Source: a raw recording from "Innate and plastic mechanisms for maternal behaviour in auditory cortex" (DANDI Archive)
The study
The authors image calcium in excitatory or inhibitory neurons of the auditory cortex of female mice during pure tones, recorded pup distress calls and calls morphed to be faster or slower. They ask how much of the cortex's sensitivity to pup calls is innate, and how pup experience and oxytocin shape it.

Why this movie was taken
It is one of many recordings collected to compare sound responses across naive and pup-experienced females; it was not chosen for what it shows. Mouse NV58 (C57BL/6) is a virgin female co-housed with a mother and litter while slowed pup calls were played, imaged in vivo 24 h after she first retrieved pups. Pure tones in half-octave steps were played, but sound times are not stored. One grey panel shows two-photon imaging of a calcium indicator (not named in the file) in excitatory neurons; a cell brightens as calcium rises with firing. The clip has 230 frames, about 0.26 s apart, from 0 to 58.62 s, taken from raw frames 280-513 of 912. A 5-frame (1.3 s) running mean and 1.1 px smoothing blur brief events; fine flicker is photon noise. Contrast is fixed; motion and bleaching are not corrected. Scale is unknown, and the picture may be rotated or mirrored.

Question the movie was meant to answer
Which excitatory neurons, if any, change their calcium signal while tones are played, and when?

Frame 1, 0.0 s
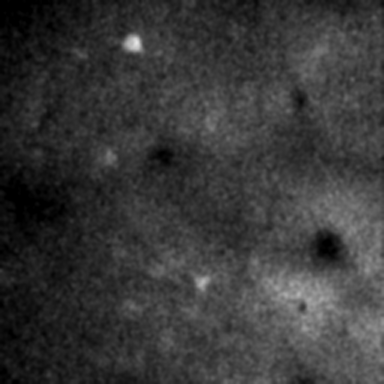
The excitatory neurons of this female's auditory cortex carry a calcium indicator, so firing, which opens voltage-gated calcium channels, should brighten a cell body within a fraction of a second and let it fade over about a second or more as calcium is pumped out. Thalamic and local cortical inputs drive these neurons, while inhibitory neighbours restrain them. In other auditory cortex recordings, responses to tones are sparse: a given frequency recruits only some cells, unreliably from trial to trial. The tones here probe that tuning one day after this virgin first retrieved pups, though without sound times a rise cannot be tied to a particular tone.

At the start, most neurons are probably near resting calcium, since few somata stand out from the diffuse glow of neuropil, the mesh of labelled dendrites and axons. One compact cell is already very bright and a smaller, angular one moderately so; a single frame cannot say whether they are firing, rich in indicator or chronically loaded with calcium. The dark, unlabelled gaps are probably blood vessels crossing the plane, whose plasma excludes the indicator. The uneven neuropil brightness more likely reflects expression, depth or overlying vessels than local activity.

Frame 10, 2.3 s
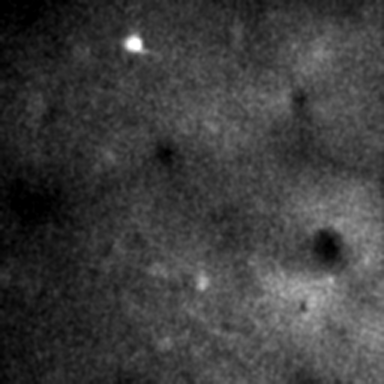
The compact upper-left neuron probably fires at the opening. Its soma brightens by about a third until 1.5 s, reaches the top of the display range and stays there, and a short process at its side, probably a proximal dendrite, brightens with it. Spikes that open calcium channels in soma and nearby dendrite would do this. A slight depth shift could also contribute, but the fine neuropil grain is no less stable than usual, the brain slides sideways very little, and the angular neuron below the central vessel keeps its brightness while its outline looks taller.

The faint soma left of the central vessel dims, perhaps clearing calcium left from earlier firing. Low in the field, one neuron faintly appears as a ring, as expected when indicator fills the cytoplasm but is kept out of the nucleus.

The neuropil brightens by nearly a tenth over the interval, in every quarter of the field. Many active dendrites and axons could share an input, possibly a tone, but one slow swell without sound times cannot show that.

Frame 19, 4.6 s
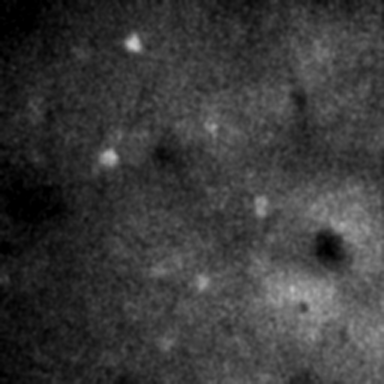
A neuron just left of the central vessel probably fired a burst, giving the first abrupt calcium transient. Its soma stays faint until about 4.1 s, then about doubles within half a second while the neuropil around it hardly changes. Firing that opens calcium channels could produce a rise that local; the running mean spreads even a sudden rise over about 1.3 s, so the real onset was sharper.

Just before, fine processes around the large vessel flash near 3.1 s, including a bright spot at its edge, and fade within about a second, as the broad neuropil swell also subsides. They are probably dendrites or axons briefly filled with calcium. Two somata follow: an oblong one left of the large vessel and one above and right of the central vessel, both rising from about 3.1 s toward 4.5 s. Meanwhile the compact upper-left neuron dims, probably clearing calcium.

The central vessel's dark profile broadens, so a slight depth shift may add to these changes, but cells moving in opposite directions fit separate activity better. The order, processes first and somata after, could reflect a shared input without proving a tone response.

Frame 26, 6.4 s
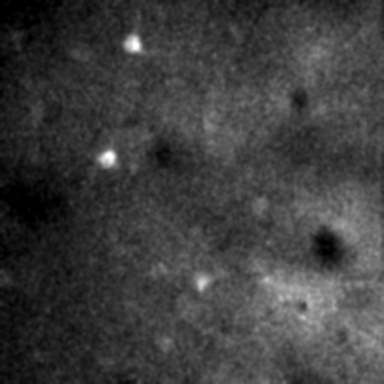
The neuron just left of the central vessel probably keeps firing. Its soma climbs until about 5.4 s, pauses, then climbs again to 6.4 s. Averaging over 1.3 s would stretch a single burst only through the first of these steps, so repeated spiking that adds calcium faster than pumps remove it fits better than one burst.

The compact upper-left neuron dims until about 5.6 s, then brightens quickly as its side process reappears. The process has followed the soma down and up again, as calcium shared between soma and dendrite would, so new firing now seems likelier than refocusing. The angular neuron also brightens, and by 6.4 s a spot and a short process light up beside the small lower-right vessel. The neuropil rises from its dip at the same time. This near-coincidence could mark a shared input.

The oblong cell and the small soma right of the central vessel fade gradually, which suits calcium clearance. A slight depth change remains possible, because the vessel's dark profile narrows again.

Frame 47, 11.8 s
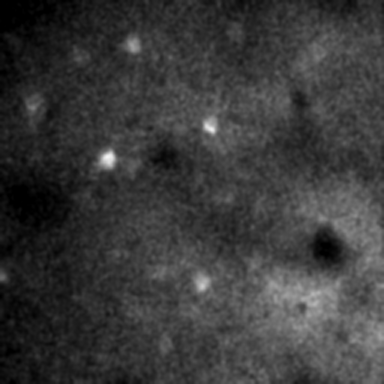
Several neurons and thin processes probably raised calcium together near 7 s, and a second group near 11 s. By 7.2 s the compact upper-left neuron peaks, a bright spot and a curved process stand out beside the small lower-right vessel, and the neuropil is about 5-6% brighter across the field; the processes fade by about 8.2 s. Thin processes clear calcium fast because of their high surface-to-volume ratio, so a brief shared input, perhaps a tone or spontaneous network activity, could explain the flash.

The compact neuron then dims over more than four seconds, probably through calcium clearance with tapering spikes. The neuron left of the central vessel declines only partly and stays bright, suggesting continued firing or chronically high calcium.

A neuron above and right of the central vessel is hardly distinguishable at 10.5 s but bright at 11.8 s, an abrupt, local rise that suits calcium entering with spikes. The angular neuron, lowest near 10.2 s, recovers as a soma toward the left side and another at the left margin emerge. These late rises could share an input. The vessel's profile changes slightly, so some refocusing remains possible.

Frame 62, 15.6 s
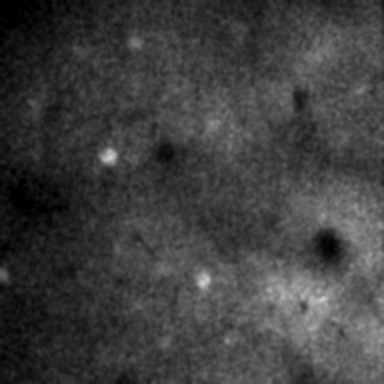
The neuron above and right of the central vessel probably ended a brief bout of firing. Its soma stays bright until about 12.3 s, drops sharply by 13.1 s and has nearly merged with the neuropil by 14.8 s. Pumps and exchangers removing calcium after spiking stops could produce that decay, and most of it precedes the clearest tissue movement.

Two other neurons brighten as it fades. The cell cut by the left margin rises more than threefold between 11.5 and 12.8 s and has lost much of that gain by 14.8 s. The angular neuron below the vessel rises alongside it but keeps climbing to about 14.1 s before dimming, which suggests repeated spiking. A common input to these two is possible, but it did not set how long each stayed active. The soma toward the upper left margin, seen emerging earlier, peaks near 12.3 s and fades.

The neuron left of the vessel declines slowly but remains bright, so persistent firing and high resting calcium are both still possible. Near 15.4 s the whole tissue slips briefly, by much less than a soma's width, while the neuropil brightens and vessel profiles sharpen, so these last changes may be partly movement.

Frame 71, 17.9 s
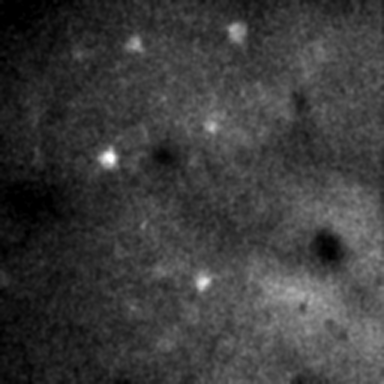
Several neurons probably began firing within about a second, the last of them at the top of the field. The neuron left of the vessel reverses its slow decline from about 16.4 s, together with the angular neuron below the vessel. The soma above and right of the vessel follows near 16.6 s. The top soma is hardly separable from the neuropil at 16.9 s, emerges at 17.2 s and is bright by 17.9 s. The compact upper-left neuron recovers more gradually.

The tissue had slipped briefly near 15.5 s, but it is back in place by about 16.5 s, before most of these rises. That order favours calcium entry, although residual refocusing remains possible for the earliest. Renewed spiking in the left neuron now seems likelier than merely a fixed high calcium level.

The near-coincident rises could reflect shared input, perhaps a tone. The neuropil does not support a broad volley at that moment: it is brightest near 15.9 s, during the slip, and is back to its usual level by 16.9 s, as the somata brighten. The activity therefore looks selective.

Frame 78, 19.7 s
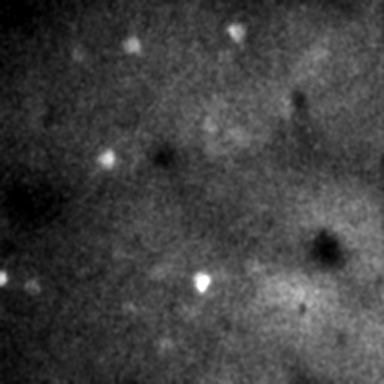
Two neurons probably fired close together: the angular one below the central vessel and one cut by the left margin. The angular soma, already partly bright, climbs again from about 18 s to 19.2 s; its centre sits at the top of the display range, so whether it then holds or still rises is hidden. The marginal soma goes from barely visible to bright by about 19.2 s, and a dimmer neighbour emerges from about 18.7 s. The tissue hardly moves sideways, so motion cannot bring these cells into view. These two cells also rose together near 11.5 s, which makes a recurring shared input plausible.

Meanwhile the neuron left of the vessel dims gradually, and the soma above and right of it fades almost into neuropil, consistent with calcium clearance. The top neuron stays bright, suggesting continued firing or slow clearance. The compact upper-left neuron brightens modestly to about 18.9 s.

The neuropil begins to brighten across the field by 19.4 s. Many dendrites and axons may now be joining in, so the recruitment no longer looks confined to a few somata, though no tone can be assigned to it.

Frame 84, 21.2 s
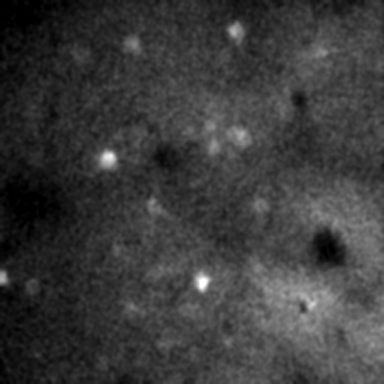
Many neuronal processes probably raised calcium together, giving a broad neuropil rise. It peaks near 20.2 s at roughly 12-13% above its usual level across the field, strongest above and right of the central vessel at about 17%, and has almost gone by 21.2 s. The large vessel's dark lumen does not follow this swell and the tissue barely moves, so a change in illumination or a sideways slip is unlikely; a small depth shift cannot be ruled out. Shared thalamic or local input, perhaps a tone, or a spontaneous wave of activity could cause it.

Somata emerge within the swell. Two neighbours right of the central vessel brighten from about 19 s and stand out near 20.7-21.0 s as the glow around them fades, and another below the vessel appears by about 20.7 s. Neighbouring somata that outlast the neuropil suggest a few cells recruited to spike within a wider input. A faint soma left of the large vessel is beginning to appear.

The compact upper-left neuron, the marginal soma and its neighbour dim, consistent with calcium clearance. The left, top and angular neurons stay bright, still compatible with sustained firing.

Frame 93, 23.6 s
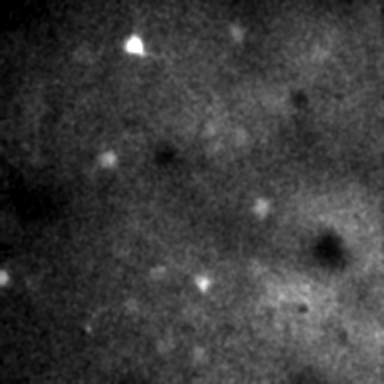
The compact upper-left neuron, bright at the start and dim since about 12 s, probably fired a strong burst or sustained train of spikes. Its soma is dim until about 21.5 s, brightens slightly by 22.0 s, then climbs steeply to become the brightest in the plane by about 22.8 s. It sits at the display limit from 22.5 s, so its peak and any early decline are hidden. A fine process beside it, probably a dendrite, brightens with it, as in its earlier bouts, which fits calcium filling soma and dendrite together better than refocusing.

The oblong neuron left of the large vessel brightens from about 20.7 s to 22.5 s, and a small soma beside the low neuron emerges by 23.5 s, while the faint soma below the central vessel vanishes. The cluster right of that vessel dissolves by about 22.5 s.

The left, top and angular neurons dim gradually, most simply through calcium clearance as firing slows. With the broad neuropil swell over, these opposing changes argue against one shared volley now.

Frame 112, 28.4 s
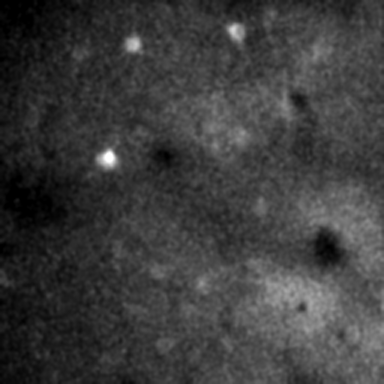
The neuron left of the central vessel probably fired a new burst, followed about a second later by the neuron at the top of the field. The first dims slightly until 26.1 s, is clearly rising by 26.6 s and is very bright by 27.6 s. The top soma stays faint at 27.6 s but is bright by 28.4 s. The larger vessel profiles change little, so calcium entry explains these local rises better than refocusing. The same two cells rose in this order near 17 s, so a recurring input, perhaps successive tones, could recruit them, but two coincidences cannot establish that.

As the top neuron rises, a small soma to its right and a streak beside the upper-right vessel begin to appear, and the neuropil recovers by about 9% from its low near 26 s. These changes leave room for an input wider than the two cells.

Meanwhile the compact upper-left neuron, the angular neuron, the left-margin neuron and the oblong one left of the large vessel fade over several seconds. Calcium removal after firing slows or stops probably explains much of this. The decay looks long for one brief burst, so tapering spiking may prolong it. The upper-left cell's side process disappears as its soma dims, as expected for a dendrite clearing calcium.

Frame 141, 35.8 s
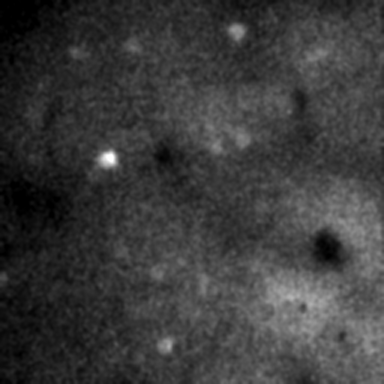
Two neighbouring neurons right of the central vessel probably fired in turn. The soma farther from the vessel emerges from the neuropil between about 31 and 32.3 s and is brightest near 33.0 s. Its smaller neighbour nearer the vessel peaks near 34.4 s, as the first is already dimming, and both fade by 35.8 s, as expected if calcium is cleared once spiking slows. They also rose together near 20.7 s, so nearby cells may share input here.

An earlier set peaks near 29.2 s: the top neuron, a small soma to its right and a streak beside the upper-right vessel, probably a dendrite. The streak fades by about 30.5 s and the small soma by about 32 s, a sequence that suits brief calcium rises cleared at different speeds. The left-margin cell peaks modestly near 30.5 s.

The neuron well below the vessel jumps from barely visible at 33.3 s to bright at 34.6 s, then dims, probably reporting a short burst. The staggered peaks could reflect local connections or separate tones, and the neuropil varies only slightly.

The upper-left soma fades over several seconds. The neuron left of the vessel stays at or near the display limit, so its true course is hidden. The top neuron brightens again from about 32 s to 33.8 s before dimming.

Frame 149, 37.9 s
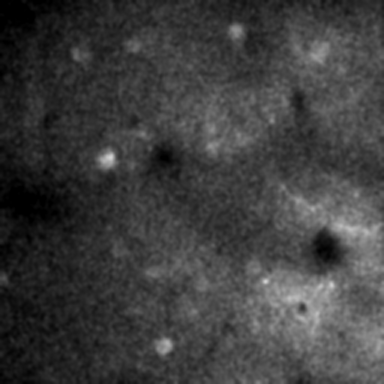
A set of thin neuronal processes around the large right-hand vessel probably filled with calcium together. They are indistinguishable from neuropil at 37.1 s, appear by 37.6 s as two branch-like strands above the vessel with bright points and a short streak below it, and brighten further by 37.9 s. They may be dendrites of one active neuron whose soma lies outside the plane, reached by back-propagating spikes or a dendritic spike, or processes of several cells sharing input. The large vessel's outline hardly changes as they appear, which favours calcium entry. However, the small vessel below it sharpens slightly, and another nearby had faded earlier, so refocusing may contribute.

A small structure between the left neuron and the central vessel brightens and fades within about a second, perhaps a brief event in a soma or process. The left neuron dims, so its signal is not simply fixed. The neuron low in the field dims, then brightens near 37.6 s alongside the processes, though one coincidence cannot establish common drive.

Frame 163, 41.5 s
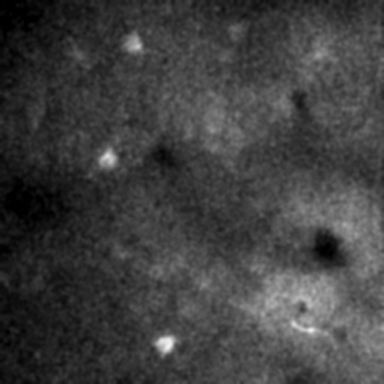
Three separated neurons probably fired nearly together at the end of this interval: the one left of the central vessel, the one low in the field, and the compact upper-left one. The left and low somata dim beforehand, the low one after a peak near 38.6 s, as expected if calcium is being cleared, while the upper-left one is steadily faint. All three brighten abruptly after about 40.9 s. A curved process below the small vessel, and a straighter strand nearby, brighten in the same half second, perhaps dendrites invaded by spikes.

The neuropil also brightens across the field from about 40 s, by about 9% overall, and most in the quarter around the upper-left and left neurons. A shared input, perhaps a tone or spontaneous network activity, could explain this coincidence, although a few cells can line up by chance and the top neuron keeps fading.

The strands around the large vessel peak near 38.4 s and largely vanish by 39.2 s, then a small spot and a short process appear there briefly. The curved process lit up at the same site near 7 s, and different sets of processes light each time, which fits brief calcium events better than a plane moving back and forth, though a slight shift may add.

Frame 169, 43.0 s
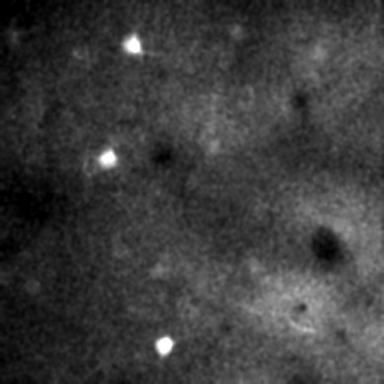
The three neurons that rose together at 41.5 s, upper left, left of the central vessel and low in the field, probably went on firing at first. All three somata brighten steeply to the display limit by about 42.0 s and stay there to 43.0 s. Because the averaging alone stretches a sudden rise over about 1.3 s and the limit hides the peaks, the hold cannot tell sustained spiking from slow calcium clearance.

The neuropil, brightest near 41.5 s, falls back to about its usual level by 43.0 s while the somata remain bright. A brief, broad input that leaves lasting calcium in a few strongly driven cells would look like this, so the parallel course strengthens the case for shared input, possibly a tone.

The upper-left soma shows its fine side process again, and a faint ring-shaped cell emerges beside the left one by 43.0 s, probably a neighbour raising its calcium. The tissue hardly moves sideways, so any contribution from refocusing is probably small.

The curved process below the small vessel peaks near 42.0 s, with a straighter strand nearby, and both fade by 43.0 s. Thin processes clear calcium quickly because of their high surface-to-volume ratio.

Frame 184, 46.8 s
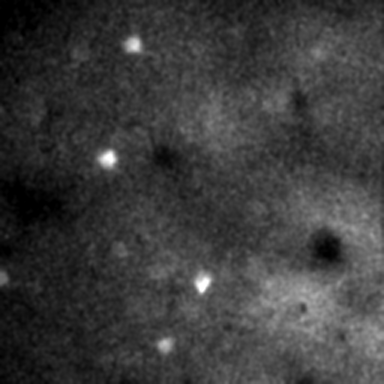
The angular neuron below and to the right of the central vessel probably began firing late in this interval, after a long quiet spell. Its soma is only a faint patch at 45.6 s, distinct by 46.1 s with a dimmer middle, probably the nucleus, and very bright by 46.8 s. Neither the neuropil around it nor the nearby vessel profiles change comparably, so calcium entry explains this fast, local rise better than refocusing. The cell at the left margin starts to rise at about the same time, near 45.3 s, but stays modest. The same pair rose together near 11.5 and 19 s, which hints at shared drive.

The earlier trio now diverges. The low and upper-left neurons leave the display limit at about 44.5-44.8 s and then dim, as expected if calcium is cleared once spiking slows. The neuron left of the vessel dims less and stays near the limit to 46.8 s, probably through renewed spikes or slower clearance. Any input the three shared therefore did not set how long each stayed active.

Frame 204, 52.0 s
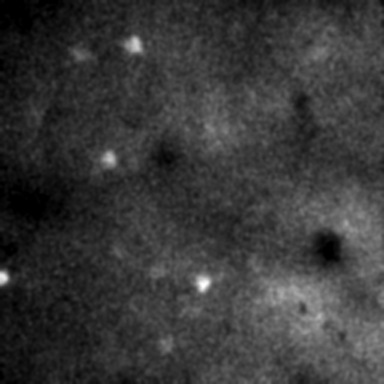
The angular neuron below and right of the central vessel probably fired two separate bouts. Its soma dims from about 47.6 s to a minimum near 49.4 s, as expected while calcium is cleared, then brightens from just after that to a peak near 51 s. The neighbouring vessel profiles change little, so renewed calcium entry explains this better than refocusing. The cell at the left margin rises slightly earlier, mainly between 48.1 and 49.4 s, and brightens further to about 52 s. These two have now been active at similar times repeatedly, but the lag differs, so a common input remains a guess.

A neuron farther left of the upper-left one rises from 47.6 s, peaks near 49.1 s and fades from about 50 s, probably reporting a brief bout. The upper-left neuron starts up again near 46.8 s, peaks near 47.9 s, declines until 51.2 s and partly recovers at 52.0 s, perhaps with new spikes. The left and low neurons dim slowly, consistent with tapering firing. A strand above the large vessel brightens briefly near 50.2 s. Activity stays staggered and confined to a few cells and processes, without a marked neuropil rise.

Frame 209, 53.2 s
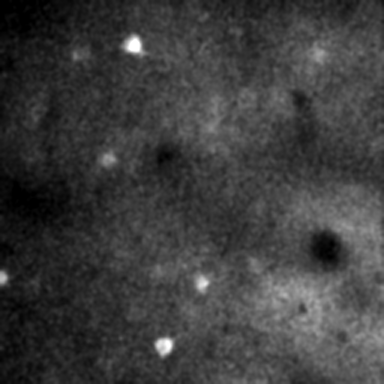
The neuron low in the field probably fired a new burst, shortly after the upper-left neuron resumed firing. The upper-left soma brightens from 52.0 s and reaches the display limit by about 52.5 s, which hides its peak. The low soma stays faint until 52.5 s, then climbs steeply and is still rising at 53.2 s. Its dimmer middle, probably the nucleus with little indicator, shows that the signal comes from the cytoplasm. The soma was already outlined at the same place and a similar size while faint, so calcium entry explains the rise better than refocusing.

The neuropil brightens at the same time, by about a tenth from its low near 52.2 s, across much of the field. A wider input could therefore accompany the two bursts, although part of this is recovery from a dip and the upper-left cell starts first.

Both cells belonged to the trio that rose together at 41.5 s, but the third, left of the central vessel, now dims. Any shared input therefore does not recruit all three reliably. The angular and left-margin neurons also fade, consistent with calcium clearance as their firing slows.

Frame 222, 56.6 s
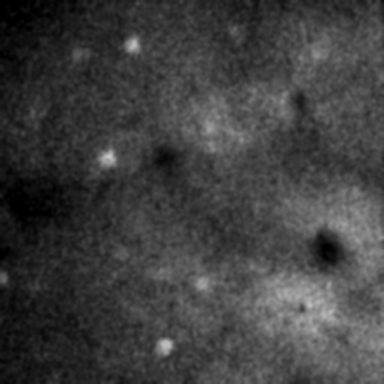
The neurons low in the field and upper left probably slowed or stopped firing, while the one left of the central vessel began a new bout. The upper-left soma leaves the display limit at about 54.0 s and the low soma at about 54.8 s; both then fade over about two seconds, which suits calcium clearance. The angular and left-margin cells dim as well. The left neuron falls to a minimum near 54.8 s, then recovers to 56.6 s. Within the earlier trio, its activity now runs opposite to the other two, further weakening the idea of one drive that recruits all three.

The neuropil dips near 54.8 s and then brightens by about 12% across the whole field by 56.6 s, most conspicuously above and right of the central vessel and around the small lower-right vessel. Calcium in many active dendrites and axons could produce this, as in the swells near 20 and 41 s. However, the tissue slips slightly near 55.8 s and the large vessel's profile becomes elongated by 56.1-56.6 s, so a depth shift may add to the glow and to the left neuron's recovery.

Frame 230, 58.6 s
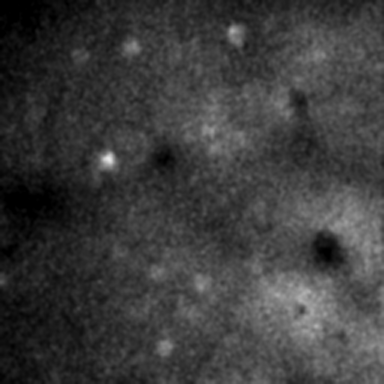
The neuron at the top of the field probably began a new bout of firing while the one left of the central vessel sustained its own. The left soma brightens to about 57.3-57.6 s, then stays bright. The top soma is faint at 56.8 s, then climbs steadily to 58.6 s, a pace that suggests repeated spikes more than one brief burst. These two rose in this order near 17 and 27 s as well, so a recurring input or indirect coupling is plausible, but the top cell faded when the left one rose at 41.5 s, so the pairing is not reliable.

The upper-left and low neurons keep dimming, as expected during calcium clearance, and the angular one stays faint. The tissue drifts slightly toward the end, so some refocusing is possible.

The neuropil swell peaks near 56.8 s and is back to its usual level by about 57.8 s over most of the field, lingering longest above and right of the central vessel. Two neighbouring somata of the cluster there brighten with it and peak near 57.5 s. A transient rise in many processes, with a few somata that outlast it, is the best reading, with no link to particular tones.

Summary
Excitatory neurons in this auditory cortex raise calcium when spikes open calcium channels, then clear it with pumps. Over 58.6 s about five bright somata and a dozen dimmer ones brightened at staggered times, each for one to several seconds. The neuron left of the central vessel was faint at 0 s, rose abruptly at about 4.1 s and was repeatedly bright afterwards. The compact upper-left neuron was bright at the start and rose again near 7, 22-23, 41-43, 47 and 52 s. The top neuron probably fired around 17, 28, 33 and 58 s. The angular neuron below the central vessel, called compact in no later note, rose near 14, 19, 46.8 and 51 s, often with the cell at the left margin. The upper-left, left and low neurons brightened together at 41-43 s, then diverged; the low cell rose again at 53 s without the left one.

The neuropil was not quiet. It swelled briefly across the field, most strongly near 20 s (about 13%), and more weakly near 7, 16, 41 and 57 s, and thin processes around the lower-right vessels flashed at some of these times. The tissue slipped only slightly, mainly near 15.5 and after 55 s, so refocusing probably explains a minor part of the changes.

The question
Partly answered. At least five excitatory neurons probably changed calcium: the left cell (4.1-5.4, 16.4-18.2, 26.6-27.6, 41.5-42, 55-57.6 s), the top cell (16.9-18.2, 27.6-29.2, 32-33.8, 56.8-58.6 s), the angular cell (11.3-14.1, 18-19.2, 45.3-46.8, 49.5-51 s), the low cell (33.5-34.8, 41-42, 52.5-54 s) and the upper-left cell (0-1.5, 5.9-7.2, 22.0-22.8, 41-42, 52.0-52.7 s). The left-margin cell also rose clearly near 12, 19, 24 and 46-52 s. Pairs in the cluster right of the central vessel rose near 20.7 and 33-34 s. The frames at 0, 28.4 and 43.0 s show the contrast best: the top cell is bright at 28.4 s but faint at 43.0 s, when the low cell is very bright. Display clipping hides the peaks of the brightest cells. Without sound times, the movie cannot say whether tones caused any change.

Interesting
1. The left neuron stays bright for many seconds, yet dims and recovers. It may fire in long bouts, clear calcium slowly or hold excess indicator. I am fairly sure the signal varies, but unsure why. Simultaneous cell-attached recording would relate spikes to brightness, and expression level could be checked afterwards.

2. Three separated neurons rise together at 41 s, during a neuropil swell, but not at 53 s. They may share an input whose effect depends on stimulus or brain state. Confidence is high for the joint rise and low for its cause: across the clip, cell onsets do not cluster more than time-shifted traces do. Motion-corrected imaging with an inert second fluorophore, repeated tones and silent trials would test whether the swells are sound-driven, spontaneous or movement.

3. The left neuron rises before the top one near 17, 27 and 57 s, but not at 4 or 41 s. This could reflect successive tones, indirect coupling or chance. The match with a lag under two seconds is better than in time-shifted traces, but the pair was picked after seeing the movie, so confidence is low to moderate. Repeating the test on all 912 frames, then photostimulating the left neuron alone, would separate these.

